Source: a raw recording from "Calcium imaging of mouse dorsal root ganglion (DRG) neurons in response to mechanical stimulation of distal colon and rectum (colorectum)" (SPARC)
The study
Mouse colorectum, spinal nerves and T12 to S1 dorsal root ganglia (DRGs) are kept together ex vivo in 32–34°C Krebs solution. The colorectum is distended, sheared by fluid flow, or exposed to chemicals while one whole DRG is filmed, to characterise colorectal afferents and map where they lie.

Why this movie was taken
It is one of many recordings, not chosen for its content. It shows the L2 DRG of a male mouse, 18.1 weeks, zymosan group (not explained in the record). VGLUT2 sensory neurons express GCaMP6f, brighter when calcium rises. The stimulus, inferred from the file name, is probably graded distension (15 to 60 mmHg steps); onset times are not recorded. Only a small share of the neurons serve the colon. Top: widefield fluorescence, reduced in size. Bottom: same field, aligned, each spot's rise over baseline relative to its surroundings (black none, white 7%), lightly smoothed; it hides field-wide changes, and movement, focus shifts or debris can light it up. 175 frames, about 35 s (timing taken from this mouse's other recordings), one frame kept in 12, so brief events can be missed. Scale not recorded.

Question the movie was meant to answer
Do any neurons in this ganglion change their calcium signal during the recording, and if so, where and when?

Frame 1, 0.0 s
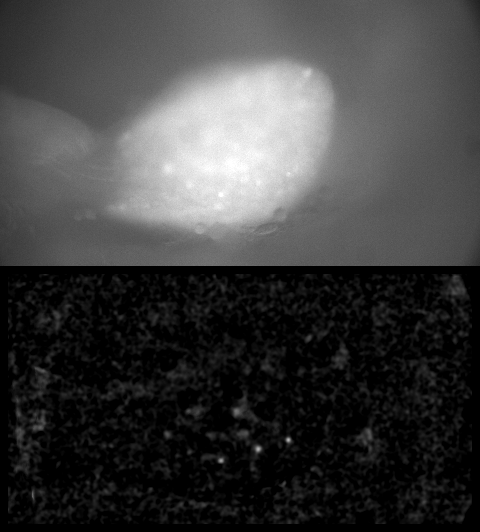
This is a whole L2 dorsal root ganglion, a capsule packed with sensory cell bodies that narrows at one end toward what is probably its nerve or root. Each neuron is pseudounipolar: one axon branch runs to a peripheral target, the other to the spinal cord. When colonic stretch opens mechanosensitive channels in a colorectal ending, spikes travel toward the cord and can invade the soma, where voltage-gated calcium channels open and GCaMP6f brightens. The probable distension steps therefore ask which somata receive colonic input. Few should, since most L2 neurons serve other tissues such as skin and muscle. Zymosan, a yeast wall extract, sensitises colonic afferents in other studies, but its role here is not stated.

At the start the ganglion glows throughout, from resting GCaMP6f in many somata plus out-of-focus light and probably autofluorescence. A few somata stand out, and a bright resting cell may simply hold more indicator. The rise map adds that three compact, probably soma-sized spots in the ganglion's lower half are already modestly above baseline, with fainter, broader patches nearby. These neurons may be spontaneously active or recovering from earlier firing, though bleaching or a focus shift could also lift first-frame values. One frame cannot tie them to the colon.

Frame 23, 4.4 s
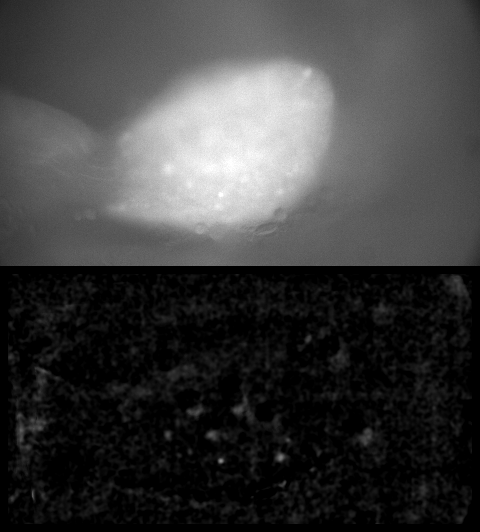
At least three neurons in the ganglion's lower half change calcium one after another, so the signal belongs to individual cells. The two spots nearer the blunt end, already raised at the start, climb to a peak by about 0.8–1.4 s, then fall away. One is gone by 3.6 s and the other nearly so. Probably each fired a short burst: spikes let calcium in through voltage-gated channels, then pumps and buffers cleared it over a second or two. As they fade, a third soma close by, dark before, lights up at about 3.6 s and is brighter at 4.4 s, also emerging in the raw fluorescence.

The third of the original spots stays nearly steady, which argues against a focus shift or bleaching as the cause of its neighbours' changes. Those two were on their way up at the start, not recovering from earlier firing.

Staggered onsets could reflect afferents with different stretch thresholds or spontaneous firing; without stimulus times, neither can be chosen.

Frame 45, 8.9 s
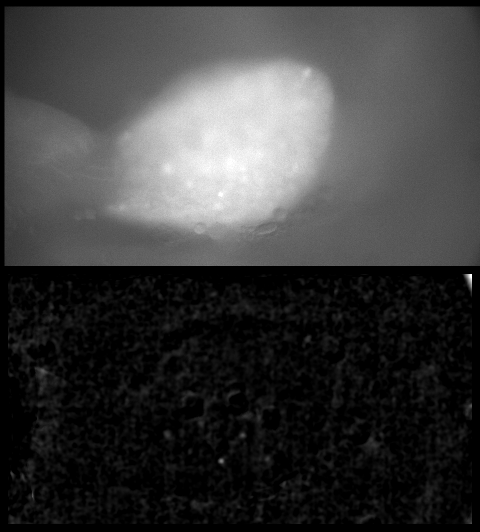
A fourth neuron fires as the third quietens, so activity keeps passing among single cells. The soma that lit up last has dimmed by 5.2 s, stays weakly raised to about 6 s and is lost by 7 s. Just beside it, on the side toward the nerve-like end, a separate soma begins to rise at about 4.8 s, while its neighbour's calcium is still falling, peaks at 6.2 s and fades, almost gone by 8.9 s. It takes about 1.6 s to halve. A rise faster than the fall fits a short burst, with calcium clearing after spiking stops.

The tissue starts to shift only at about 6.2 s, after this rise was well under way, so movement did not cause it. The broader patches dim with the shift, some leaving dark, edged shapes, so they are poor evidence of calcium. The long-steady spot persists, perhaps tonic firing or a fixed bright cell.

A faint spot deeper inside the ganglion at 8.9 s may be another cell starting. Close neighbours need not share a target: probably each fires independently, and colonic input remains unproven.

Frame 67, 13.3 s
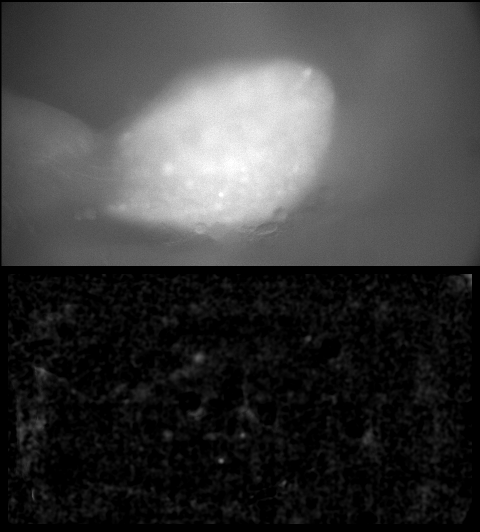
No neuron fires a clear burst in this interval; only weak candidates appear. A spot about ten pixels wide among the lower-half cells, between the dim, larger soma toward the nerve-like end and the spot deeper inside the ganglion, strengthens from about 10.3 s and fades by 13.3 s. The same patch was already present, and stronger, in the first six seconds, dimmed when the tissue shifted at 6.2–7 s and returns as the shift relaxes. Movement or focus therefore explains it better than spiking.

A second spot emerges near the opposite margin at about 11.5 s and is brightest at 12.5–13.3 s, though it is not distinct in the raw fluorescence. The tissue barely moves while it brightens, so weak calcium entry in a larger or deeper soma is possible, but it is broad and sits at the end of a faint band, so it remains uncertain.

The deeper spot seen at 8.9 s dips near 11 s and returns, without a clear burst. The third cell to fire, near the margin toward the blunt end, shows a slight, brief rise at about 10.4 s, too weak to call. The long-steady spot persists. Quiet between bursts suits neurons that fire intermittently, whatever drives them.

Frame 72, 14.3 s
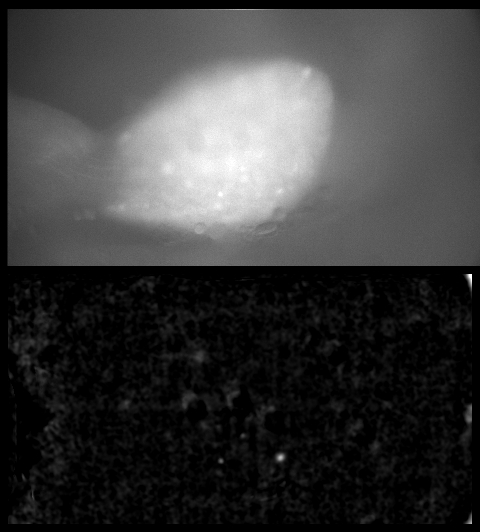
A neuron that fired earlier fires again, giving the clearest response of this interval. Its compact soma lies in the ganglion's lower half, near the margin toward the blunt end, at the same position as the third cell to fire, which peaked at 4.2 s. It is near baseline at 13.3 s, faint at 13.5 s and bright by 13.9 s, then climbs slightly through 14.3 s, higher than in its first burst. It also stands out in the raw fluorescence. A rise within about 0.4 s fits a burst of spikes opening somatic calcium channels, and the hold suggests that firing continues.

The tissue begins a slow slide within 0.2 s of this rise. Most of the slide comes later and only this soma brightens so strongly, so movement is an unlikely cause of the signal, but whatever pulled the tissue could have driven the cell. The slide does flip bright crescents to the other side of the dim somata, so those are not calcium. The spot near the opposite margin dims and blurs, weakening its claim as a responder. A second burst nine seconds after the first shows that the cell can fire repeatedly; its first burst came without any tissue movement.

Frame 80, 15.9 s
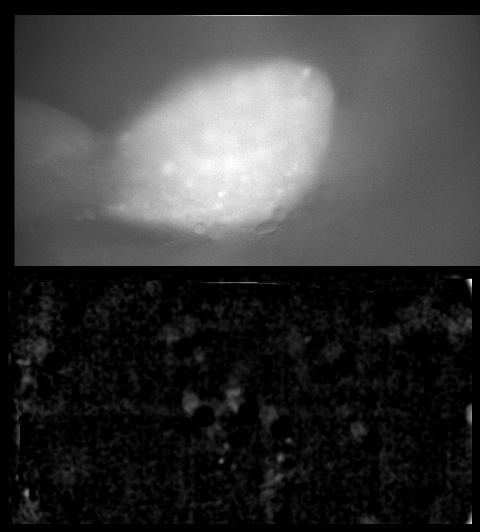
The neuron near the margin toward the blunt end begins clearing calcium, but does not fall silent. Its rise is highest at 14.3–14.5 s, drops to about three fifths by 15.3 s and is still about half its peak at 15.9 s; it weakens in the raw fluorescence too. Probably spiking slowed near 14.5 s, fewer voltage-gated channels opened, and pumps and buffers lowered calcium, with indicator kinetics adding to the lag. The slowing fall suggests some spikes continue.

Beside it, farther from the lower margin, one of the two cells that fired at the start is raised again. Its soma brightens from 14.5 s, reaches about two fifths of its first peak at 15.3–15.5 s and is already falling by 15.9 s. The matching position and compact shape favour a weak second burst over a movement effect.

The tissue drifts through this interval, which may exaggerate some changes, but the long-steady spot persists. Paired bright and dark patches strengthen beside several large somata, as drift would produce, so they are not evidence of firing. Two faint spots close to the steady one, the nearer to the lower margin appearing from about 15.7 s, could be weak responders, but arise during the same drift.

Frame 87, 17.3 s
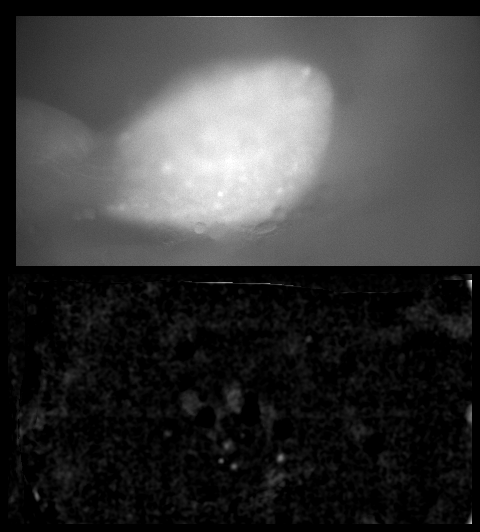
The neuron near the margin toward the blunt end resumes firing before its calcium has cleared, while another soma probably joins in, so activity now overlaps. The marginal cell's calcium sinks to about a third of its burst peak at 16.7–16.9 s, then nearly doubles by 17.3 s. The early cell beside it, farther from the lower margin, fades over the same period, as calcium clears after its weak second burst.

The weak spot beside the long-steady one is distinct by 16.1 s and stays up through 17.3 s. Both rising spots hold or strengthen as the broad patches around the large somata dim, so drift alone no longer explains them well. The spot beside the steady one shows a small, slow rise, which suggests sparse spiking rather than a tight burst.

A third, broader spot deeper in the ganglion, faint since about 15.5 s, also brightens modestly from about 16.9 s. Faint spots on two bright resting structures, one toward the nerve-like end and one near the blunt tip, are weaker evidence, since a slight focus change could lift them.

Overlap could reflect a shared stimulus, such as distension, or independent firing.

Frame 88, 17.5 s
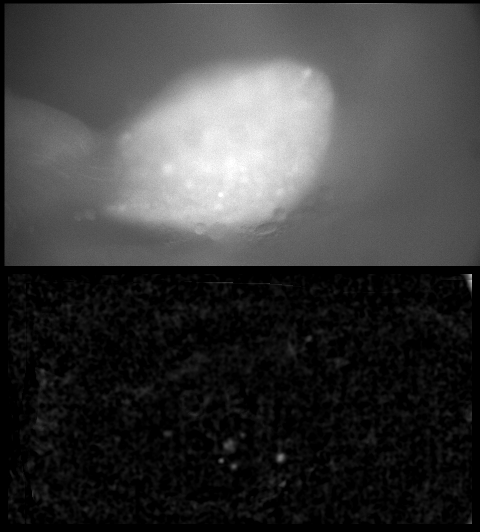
The cells that were raising their calcium hold it through a sudden tissue movement, which makes them more convincing responders. The preparation jumps within 0.2 s back close to its starting position. The broad patches and dark shapes around the large somata vanish together, much faster than calcium cleared after the earlier bursts, so movement or focus explains them.

The neuron near the margin toward the blunt end, which fired at 13.9 s and has just started to climb again, is the brightest, and the one next to the long-steady spot persists. The deeper, broader spot also survives at similar strength, so it is now a likelier third responder, perhaps lying slightly below focus. Sustained calcium in all three probably means spiking continues at a low rate. A small faint spot close to the deeper one is too weak to call.

The spots on the two bright resting structures remain, but are still faint. The same slow slide and sudden return come at nearly the same times in two other distension recordings of this ganglion, and not in two shear-flow recordings. The slide from about 13.4 s to this jump therefore probably marks one distension step, with the pressure now released. No responder stops at the release.

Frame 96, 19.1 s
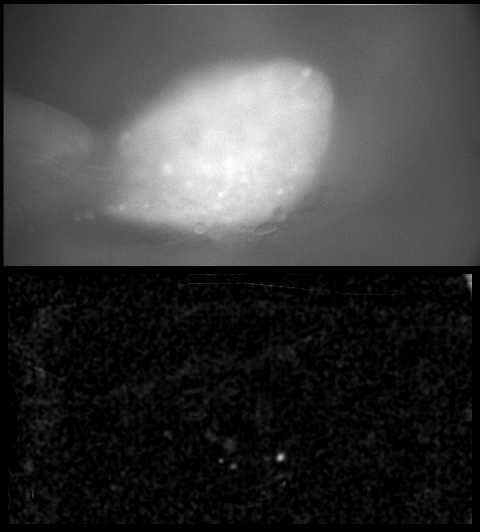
One neuron raises its calcium further while its companions hold or decline, so the overlapping responses are separating. The soma near the margin toward the blunt end, the cell that fired at 13.9 s, climbs steadily from 17.5 s and is about half as high again by 19.1 s, when it also stands out in the raw fluorescence. The tissue hardly moves meanwhile, so this is calcium. A climb over more than two seconds differs from its own abrupt earlier burst. Probably its firing rate is increasing, so calcium enters faster than pumps and buffers remove it.

The neuron beside the long-steady spot stays modestly raised. The deeper, broader spot ends weaker, and its faint neighbour is lost. Patches and dark shapes around the large somata return at 17.7 s and vanish again by 19.1 s. Since 17.5 and 19.1 s are similarly free of them, the deeper spot's decline may be calcium clearing, though focus could contribute.

The spot near the blunt tip fades as well, so it remains unconvincing. If the last tissue return released a distension step, this cell is building up its firing between steps, which a simple stretch response would not predict; after-discharge or spontaneous firing could produce it.

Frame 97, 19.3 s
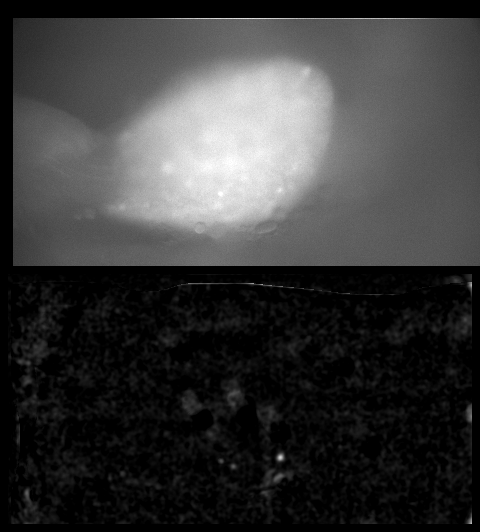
No neuron starts or stops firing clearly in this 0.2 s; the main event is a larger movement of the whole preparation. The neuron that had been building up its calcium stays the brightest, at or slightly above its previous level, and still stands out in the raw fluorescence, so it is probably still spiking. The long-steady spot and the neuron next to it also persist.

The deeper, broader spot is lost at the same moment, along with the faint spot on the bright resting structure toward the nerve-like end. The earlier bursts took more than a second to halve, so a focus change or displacement is the likelier cause. This weakens the earlier reading of the deeper spot as a third responder.

Patches and dark shapes return around the large, dim somata as these blur in the raw fluorescence, and new streaks along the lower margin follow edges there, so neither shows firing. A jump at almost this time also occurs in two other distension recordings of this ganglion, but not in two shear-flow ones, so the next distension step has probably begun. No soma answers it within this first moment.

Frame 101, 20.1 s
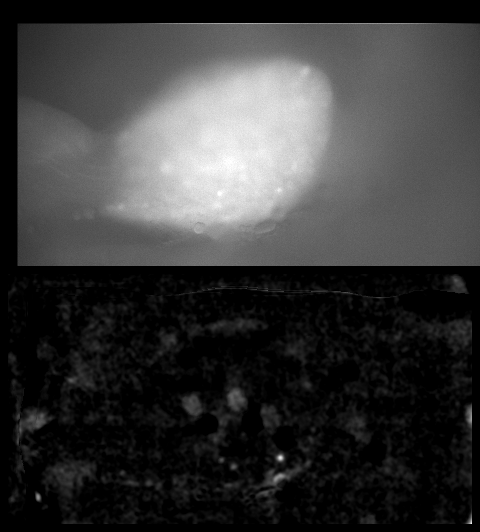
No new neuron fires clearly; the one that was building up its calcium before the movement raises it slightly more, so it has probably gone on spiking. Its soma stays the brightest compact spot throughout. Followed through the drift, its contrast in the raw fluorescence rises slightly by 20.1 s even as other bright somata lose theirs to softer focus, so calcium is not yet clearing. It has been climbing for about three seconds, longer than the earlier bursts, whose half-widths were two to three seconds, which suggests sustained firing. The long-steady spot and the neuron beside it also persist, both weak.

The preparation keeps sliding slowly after its jump. Patches paired with dark shapes strengthen around the large, dim somata, and others appear outside the ganglion, in tissue toward the nerve-like end. Their spread beyond the sensory cell bodies supports movement over calcium. The deeper spot has not returned, so whether it was a responder stays unsettled. A sustained response would suit a slowly adapting stretch afferent during held distension, but the climb began before this movement, so ongoing firing fits at least as well.

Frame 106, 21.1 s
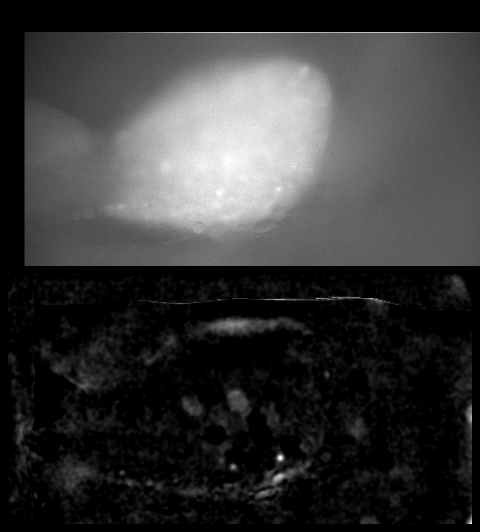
The neuron that built up its calcium raises it further for another second, so it has now been climbing for about four seconds. Its soma remains the brightest compact spot, and its signal is about a sixth higher at 21.1 s than at 20.1 s, in the raw fluorescence too once the drift is followed. If spiking had stopped, the earlier bursts suggest the signal would have begun to fall. Calcium entry still exceeds what pumps and buffers remove.

The weak neighbour of the long-steady spot strengthens by about half from 20.3 to 20.9 s, which may mean that it fires a little more. The long-steady spot becomes hard to see in the rise map, yet its soma keeps almost the same contrast in the raw fluorescence, so it has not clearly quietened. Both changes are small and coincide with tissue drift.

The preparation keeps sliding, and a broad band brightens gradually along the opposite margin. Its spread along the ganglion's edge fits displacement or a focus change, not coordinated firing. No new neuron responds clearly.

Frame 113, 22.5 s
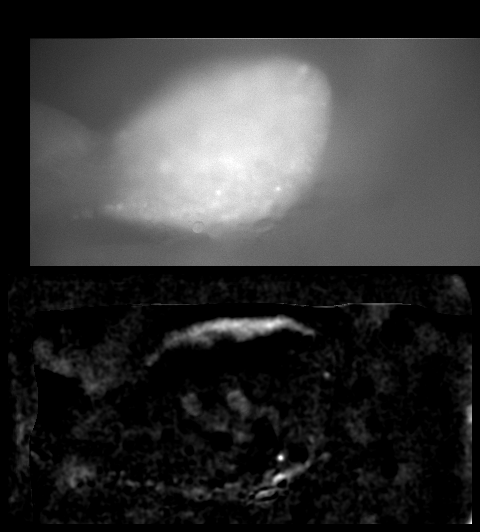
The neuron that built up its calcium reaches its highest level at about 22 s and still holds it at 22.5 s, five and a half seconds into its climb. Its soma stays the brightest compact spot, and its contrast in the raw fluorescence peaks too. The level-off suggests that calcium entry now only matches what pumps and buffers remove, so firing is probably steady. Its weak neighbour beside the long-steady soma fades gradually between 21.1 and 22.3 s to under a third of its level. That could be calcium clearing after a few spikes, but such a small signal could also drop out of focus during the continuing drift.

A small spot just inside the margin near the blunt end, weak at 21.1 s, is clearer from about 21.7 s and remains raised. It may be another neuron beginning to spike weakly, but its place at the edge makes displacement a serious alternative.

The band along the opposite margin brightens smoothly and lengthens as the preparation slides, which supports movement of the ganglion's edge over calcium entry. The patches over the large somata soften during the same drift.

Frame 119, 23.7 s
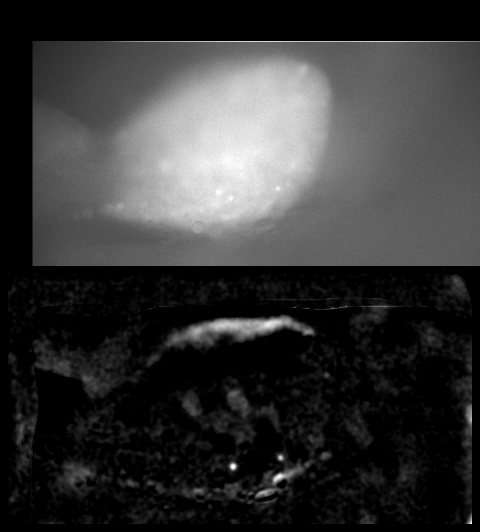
The weakly active neuron beside the long-steady soma now fires abruptly, while the cell with the long climb begins to lose calcium. The sparse signal that this neuron showed from about 16 to 21 s had almost faded by 22.5 s; its soma brightens at 22.7 s, is near the top of the rise scale by 23.1 s and still high at 23.7 s. It also appears in the raw fluorescence, for the first time as clearly as its bright neighbour. That neighbour, the long-steady soma, shows no rise, so steady brightness and sudden firing are separate properties of adjacent cells. The climb over about 0.4–0.6 s fits a spike burst after sparse spiking, and the hold suggests continued firing.

The long-climbing neuron dims gradually, by about a fifth at 23.7 s. Probably its spiking is slowing, letting pumps and buffers overtake calcium entry, though slight drift could contribute. The opposite-margin band and broad patches barely change, so movement does not explain the new burst.

The spot near the blunt end also weakens, making it a poor candidate. Opposite changes in two cells suggest separate drives, or different adaptation to a shared one.

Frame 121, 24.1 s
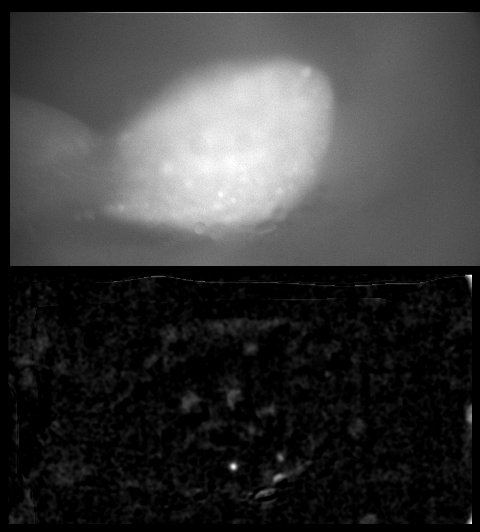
The long-climbing neuron keeps losing calcium, while the neuron that fired at about 23 s still holds most of its rise. The former, already dimming at 23.7 s, drops by nearly half by 24.1 s. It remains above its resting contrast in the raw fluorescence, though more diffuse, so it has not returned to baseline. Its decline began before the tissue moved, and other somata look sharper at 24.1 s, so probably its spiking has slowed and pumps and buffers are lowering the calcium. The last step is faster than the earlier bursts cleared, however, so the movement probably exaggerates it.

The newer responder stays compact and bright, perhaps slightly lower at 24.1 s, so it has either kept firing or only begun to clear.

The preparation jumps most of the way back between 23.9 and 24.1 s, and the opposite-margin band nearly vanishes with it, which supports the reading of the band as movement. If the slide since 19.3 s was a distension step, it has just ended, and only the long-climbing cell falls sharply with it. A faint, broad spot left just inside that margin is too weak to call. No new neuron fires clearly.

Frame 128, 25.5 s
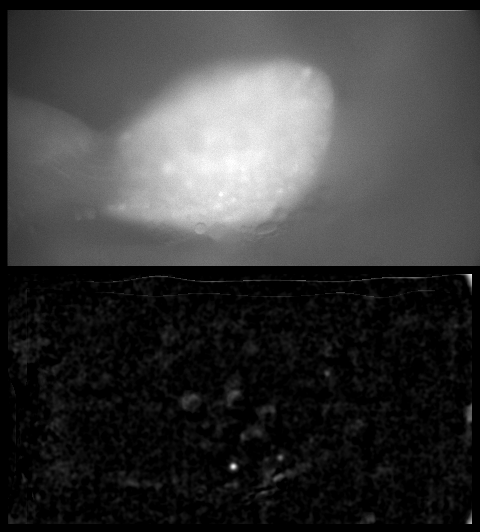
The neuron that fired at about 23 s is probably still spiking. Its soma remains the brightest compact spot through 25.5 s, about two and a half seconds after it became bright, and still stands out in the raw fluorescence. The earlier short bursts had fallen to half or less by this stage, so continued calcium entry, balanced by pumps and buffers, explains its plateau better than slow clearance.

The long-climbing neuron levels off at about two fifths of its highest rise instead of clearing, and its soma stays above its resting contrast in the raw fluorescence. With pumps and buffers at work, a level held for more than a second suggests that it still spikes sparsely.

A small spot inside the blunt end becomes discernible from about 25.1 s and is clearest at 25.5 s. It could be another neuron starting to fire, but it is weak, not distinct in the raw fluorescence, and coincides partly with a tissue shift. That shift removes the dark shapes beside two large somata within 0.2 s and leaves one rounded patch, so movement, not new calcium entry, explains their changed appearance.

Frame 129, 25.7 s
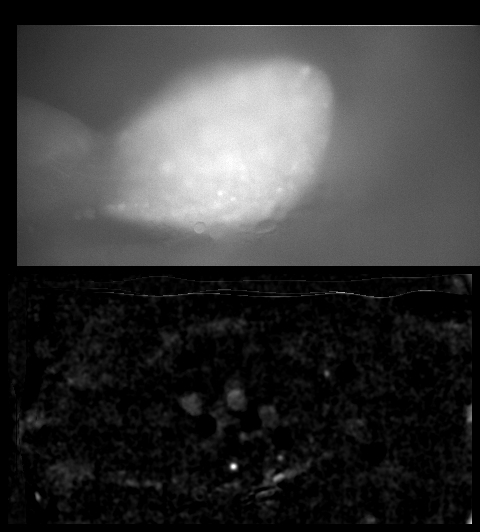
No new neuron fires clearly in this 0.2 s; the neuron that became active at about 23 s probably keeps spiking. Its soma holds almost the same rise and remains distinct in the raw fluorescence, even as the preparation jumps and the larger somata around it lose sharpness. A focus artefact would be unlikely to leave this one cell so steady, so continued calcium entry is still the best explanation.

The formerly long-active neuron stays a faint spot, slightly weaker at most, which fits residual calcium or sparse firing. The small spot inside the blunt end also survives the jump at similar strength. That makes simple displacement a little less likely, but it remains too weak to call a responder.

Dark shapes return beside the large, dim somata and their patches strengthen, while faint bands reappear along both margins. Such an abrupt, simultaneous reversal of the change at 25.5 s again points to movement and focus, not coordinated calcium entry.

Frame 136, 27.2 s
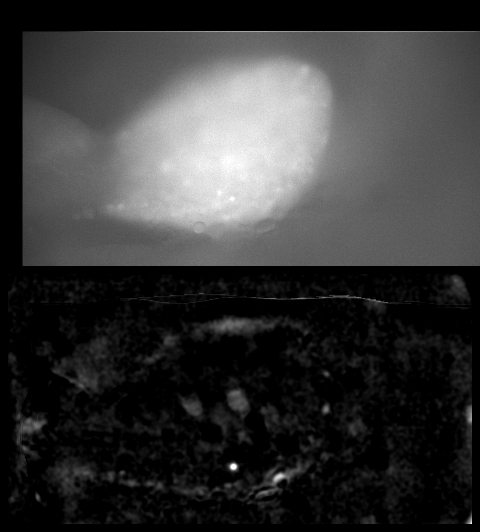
The neuron that fired at about 23 s raises its calcium further, about four seconds into its response, so it is probably still spiking, perhaps faster. Its spot is slightly larger and brighter by 26.6–27.2 s. In the raw fluorescence its soma now outshines the long-steady soma beside it, which it did not at 25.7 s. The rise map is at its ceiling here and hides part of the increase. Sharper focus could contribute, but the steady neighbour does not brighten with it and other bright somata gain no contrast.

The long-climbing neuron's weaker signal falls by about half between 26.1 and 27.0 s and is hard to see in the rise map, though its soma stays above its resting contrast in the raw fluorescence. Some calcium is probably being cleared, but drift could also hide part of so weak a signal, so it need not be silent.

Along the blunt end, the small spot fades while another appears at the margin from about 26.6 s. The opposite-margin band brightens as the preparation slides, so movement may explain this exchange, and neither spot is a secure responder.

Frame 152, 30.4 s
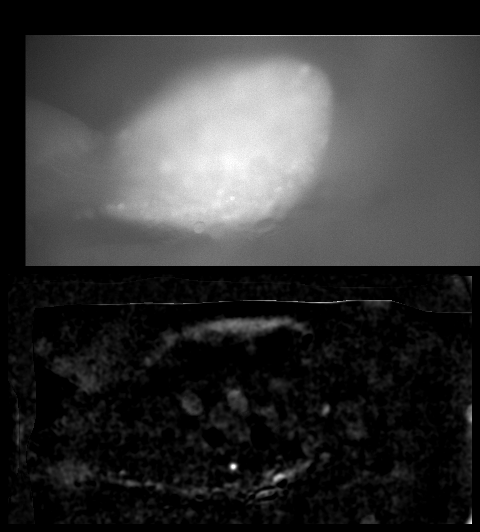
The neuron that fired at about 23 s is probably still spiking, now more than seven seconds into its response. Its soma stays the brightest compact spot throughout. The rise map is at its ceiling, but in the raw fluorescence its contrast falls by about a fifth from 27.2 to 30.4 s, while most other bright somata barely change. So its calcium is probably starting to decline slowly, which blur alone would not explain. The earlier short bursts fell to half in less than two seconds, so calcium entry must still nearly balance the pumps. A slowly adapting afferent under held stretch would behave this way, as would a tonically active neuron.

The long-steady soma beside it loses about a third of its raw contrast over the same period. Since other resting somata keep theirs, it may be a tonically active cell that is quietening, though a local focus change cannot be excluded. The long-climbing neuron shows a weak rise again from about 27.4 to 29.2 s and then fades, perhaps a last few spikes.

No new neuron fires clearly. The spot at the blunt margin persists without growing into a burst. The opposite-margin band brightens and lengthens, mainly between 28.2 and 29.4 s, as continuing drift of the ganglion's edge would produce.

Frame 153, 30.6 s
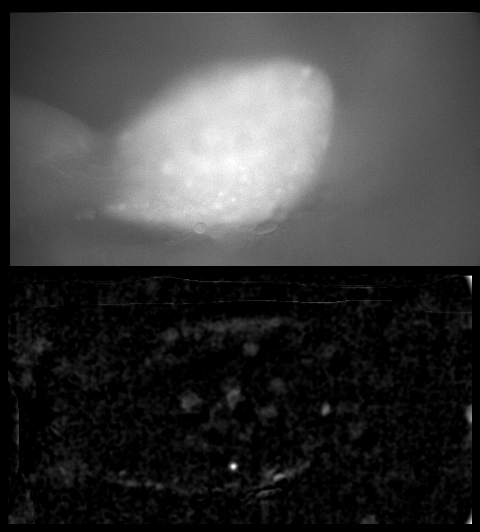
No neuron starts firing clearly in this 0.2 s, and the neuron active since about 23 s keeps most of its calcium, so it is probably still spiking. Its compact rise survives an abrupt movement of the preparation, slightly smaller. Other resting somata sharpen at the same time, but this cell does not regain contrast with them, so its fainter look at 30.4 s was not only soft focus; its calcium is probably easing down. The long-steady soma beside it also stays dim.

The opposite-margin band fades sharply and the lower-margin streaks weaken as the tissue moves, far faster than calcium cleared after the earlier bursts. That supports the reading that they mostly marked displaced edges. Several faint, rounded patches appear deeper in the ganglion at the same moment. Their simultaneous onset suggests large somata coming into focus, not neurons recruited together.

The small spot near the blunt margin holds its strength while those edges fade. This makes it a slightly better candidate for a weakly active neuron, though with no clear burst it remains unproven.

The movement carries the tissue most of the way back. If the slide since 25.7 s was a distension step, it has just been released.

